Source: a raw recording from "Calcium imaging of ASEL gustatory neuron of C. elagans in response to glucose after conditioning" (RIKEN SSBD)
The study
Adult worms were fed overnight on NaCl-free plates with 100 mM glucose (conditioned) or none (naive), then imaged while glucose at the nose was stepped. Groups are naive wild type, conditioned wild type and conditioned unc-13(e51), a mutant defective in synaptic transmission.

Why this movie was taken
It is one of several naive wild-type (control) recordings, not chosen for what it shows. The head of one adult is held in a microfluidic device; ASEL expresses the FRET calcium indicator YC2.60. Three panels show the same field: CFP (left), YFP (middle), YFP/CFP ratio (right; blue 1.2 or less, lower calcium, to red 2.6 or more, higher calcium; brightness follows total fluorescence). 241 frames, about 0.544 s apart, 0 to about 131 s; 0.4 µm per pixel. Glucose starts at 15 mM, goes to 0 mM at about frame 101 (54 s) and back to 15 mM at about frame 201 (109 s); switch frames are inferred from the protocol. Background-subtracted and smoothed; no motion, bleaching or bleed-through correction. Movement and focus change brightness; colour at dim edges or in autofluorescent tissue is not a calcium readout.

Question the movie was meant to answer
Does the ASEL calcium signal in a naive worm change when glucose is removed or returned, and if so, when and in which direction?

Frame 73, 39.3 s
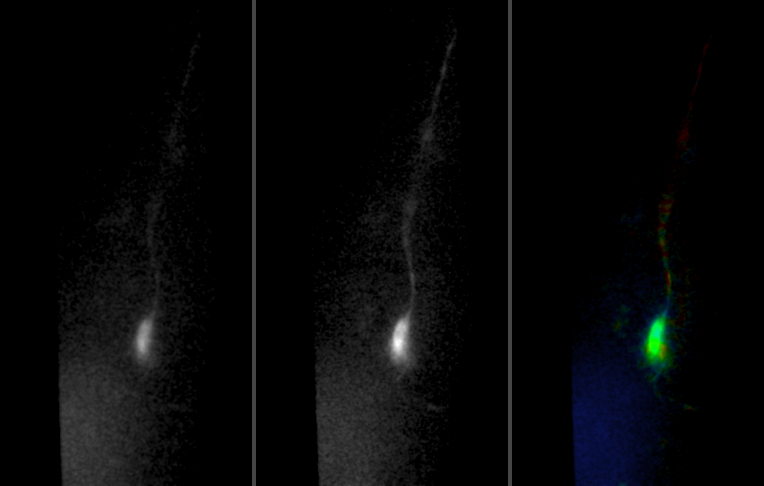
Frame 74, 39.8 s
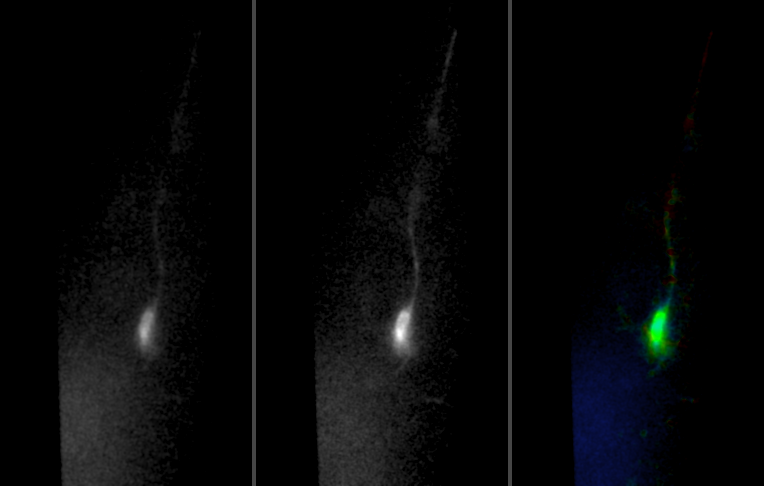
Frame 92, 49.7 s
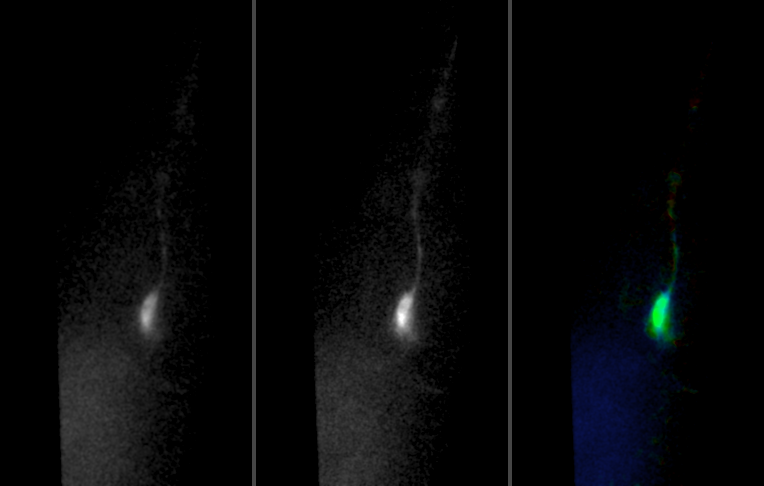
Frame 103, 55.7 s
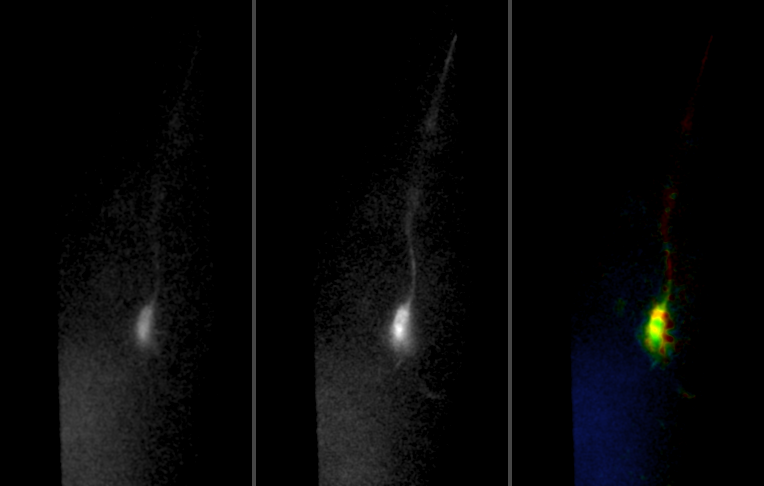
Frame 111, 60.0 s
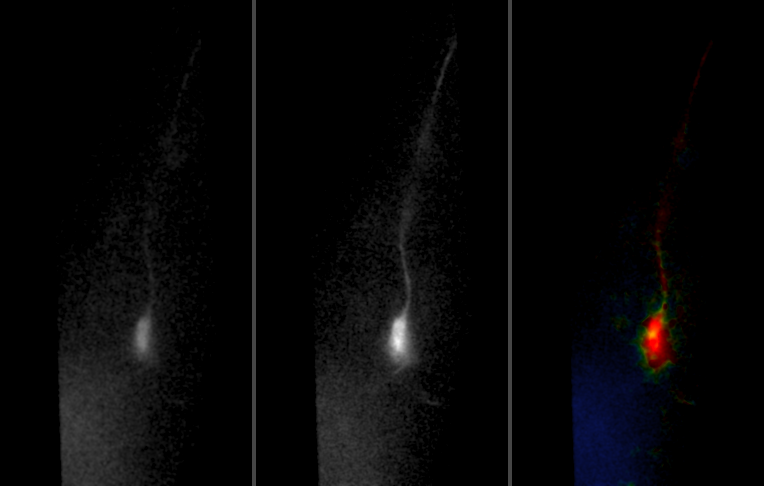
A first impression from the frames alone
Naive ASEL responds to loss of glucose with a large, fast calcium rise, opposite in sign to its salt response. Seen: the soma ratio goes from about 1.6 at 54.6 s to about 2.7 by 58 s, CFP falls while YFP rises, and the tissue behind keeps its low ratio. Known: ASEL is an ON cell for NaCl. Inference: either ASEL uses a separate transduction route for glucose, or glucose tonically suppresses a conductance that opens when glucose leaves. A flow, pressure or osmotic step at the valve switch is not excluded. The study probably set out to find this, so its novelty lies in the mechanism.

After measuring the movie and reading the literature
Worm taste neuron fires when glucose leaves
When glucose is removed from the fluid at a worm's nose, calcium in the taste neuron ASEL rises within seconds in all four control worms examined (weakly in one), which is the published result of the study that made the movie.

Several tests the interpretation needs cannot be run: there is no buffer-to-buffer switch, glycerol control, transduction mutant, naive unc-13 or salt step among these movies. The rise is seen; its cause by glucose itself and its mechanism are not tested here.

ASEL, the left salt-tasting ASE neuron, raises its calcium when the glucose solution leaves the nose. In this naive worm the soma YFP/CFP ratio goes from 1.61 at frame 101 to 2.71 at frame 107, about 3 s. CFP falls about 26% while YFP rises about 15%, with a correlation of -0.96; focus or movement would push both the same way. Tissue away from the neuron is flat, 0.80 to 0.78, and any background shift is far too small. None of 211 windows elsewhere in the movie shows as large a jump. The dendrite rises too. Frame smoothing could not create opposite changes in two channels.

The rise appears within one to two frames of the switch in 4 of 4 naive movies, and in 3 of 4 it exceeds every other jump in that movie. Naive13 is the exception: it was already rising and has spontaneous events as large. One conditioned unc-13 worm responds strongly, though it then moves. The one conditioned wild-type worm opened does not respond in step. A drop on glucose return is not distinct from other drops in 5 of 6 movies, so I claim only the removal response, in naive worms.

None of this is new. The matching paper, PMC10503759, says in its abstract that ASEL activity increases when glucose decreases; the Fig 2C and 2D captions describe traces and peaks for 14 naive worms. It also draws the first reader's contrast, activation by increased Na+ but decreased glucose, and builds its behavioural model on it.

The paper reduces some doubts. Its buffer was set to 350 mOsm with glycerol, so a simple osmotic step is unlikely, and ASER does not respond after conditioning, which argues against flow or pressure. If glycerol replaced glucose, it would rise by about 15 mM at the switch; this is my inference and I found no control for it.

A separate transduction route and a glucose-suppressed conductance remain equally untested. Persistence in unc-13 favours independence from fast synaptic input, but only in conditioned worms, and the authors leave neuropeptides open. Relay is plausible, since ASEL's response to benzaldehyde removal depends largely on AWC (PMC4577979).

Verdict: a clear example of the source paper's main imaging result, mechanism unknown, low interest.

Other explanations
1. Movement, focus, autofluorescence or processing. For: no motion correction, frame-by-frame background subtraction. Against: anti-phase channels, flat tissue, tissue-box change of 0.001-0.003 against about 0.1 in the soma. About 2% for the main movie; movement does corrupt unc-13_2 after about frame 107.

2. Spontaneous event at the switch. For: spontaneous transients in naive5, naive13 and conditioned WT_4; naive13 alone would not exclude chance (2 of 211). Against: 0 of 211 windows in naive6, naive5, naive1 and unc13_2. About 1%.

3. Osmotic step. Against: Methods state 350 mOsm adjusted with glycerol, but the sentence does not separately state the 0 mM buffer. About 4%.

4. Flow or pressure at the valve. Against: no ASER response to the same switch, after conditioning; no rise on return in the naive movies. For: no buffer-buffer control found. About 4%.

5. Rise in glycerol, about 15 mM if it replaced glucose. Inferred from Methods; no control found in the passages read. About 5%.

6. Relay from another sensory neuron, a subset of the glucose explanation. For: ASEL's response to benzaldehyde removal is secondary to AWC (PMC4577979). Against: the rise persists in unc-13, conditioned only. About 25-30%.

7. Separate transduction route versus tonic suppression of a conductance: nothing here discriminates.

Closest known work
Nearest, opened: PMC10503759, the source. Same neuron, stimulus, sign, timing and contrast with Na+. Nothing in the observation is left as new; only the mechanism is open, and this movie does not address it.

PMC4577979 (opened, ASEL passages): ASE neurons respond to removal of benzaldehyde, with ASEL secondary to AWC. Same OFF sign to a non-salt cue; stimulus and route differ.

PMC6333676 (opened, selected passages): states ASEL is activated by NaCl increase and ASER by decrease; buffers balanced to 350 mOsm with glycerol. Salt only.

PMC6401061 (abstract only, not opened): all-or-none ASEL depolarization to NaCl needing EGL-19.

PMC8429449 (abstract only, not opened): ASE calcium plasticity to NaCl.

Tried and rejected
Artefact tests that left the main effect standing: ROI size, saturation exclusion, C/Y correlation, 8-frame jump rank, tissue control, background-shift check, pre-step slope.

Went against or limited the reading: conditioned WT_4 shows no time-locked rise; naive13 is no larger than its own spontaneous events; unc-13_2 moves up to 68 px per frame near the step and its tissue ratio drifts 1.02 to 1.09; a drop at glucose return is not distinct from other drops in 5 of 6 movies. The first tissue ring was contaminated by neuron signal in naive13 and naive1 and was replaced by a low-ratio mask.

A dendrite lead over the soma cannot be claimed at 0.54 s per frame with a noisy dendrite. Six searches found no other report of ASEL and glucose and no transduction route.

Excerpting and projection: all 241 frames were decoded. The movie is single-view widefield-type data with smoothing of 0.9 px in CFP and YFP, too little to make opposite changes in two channels; I recomputed the ratio from those panels and did not use the colour panel.

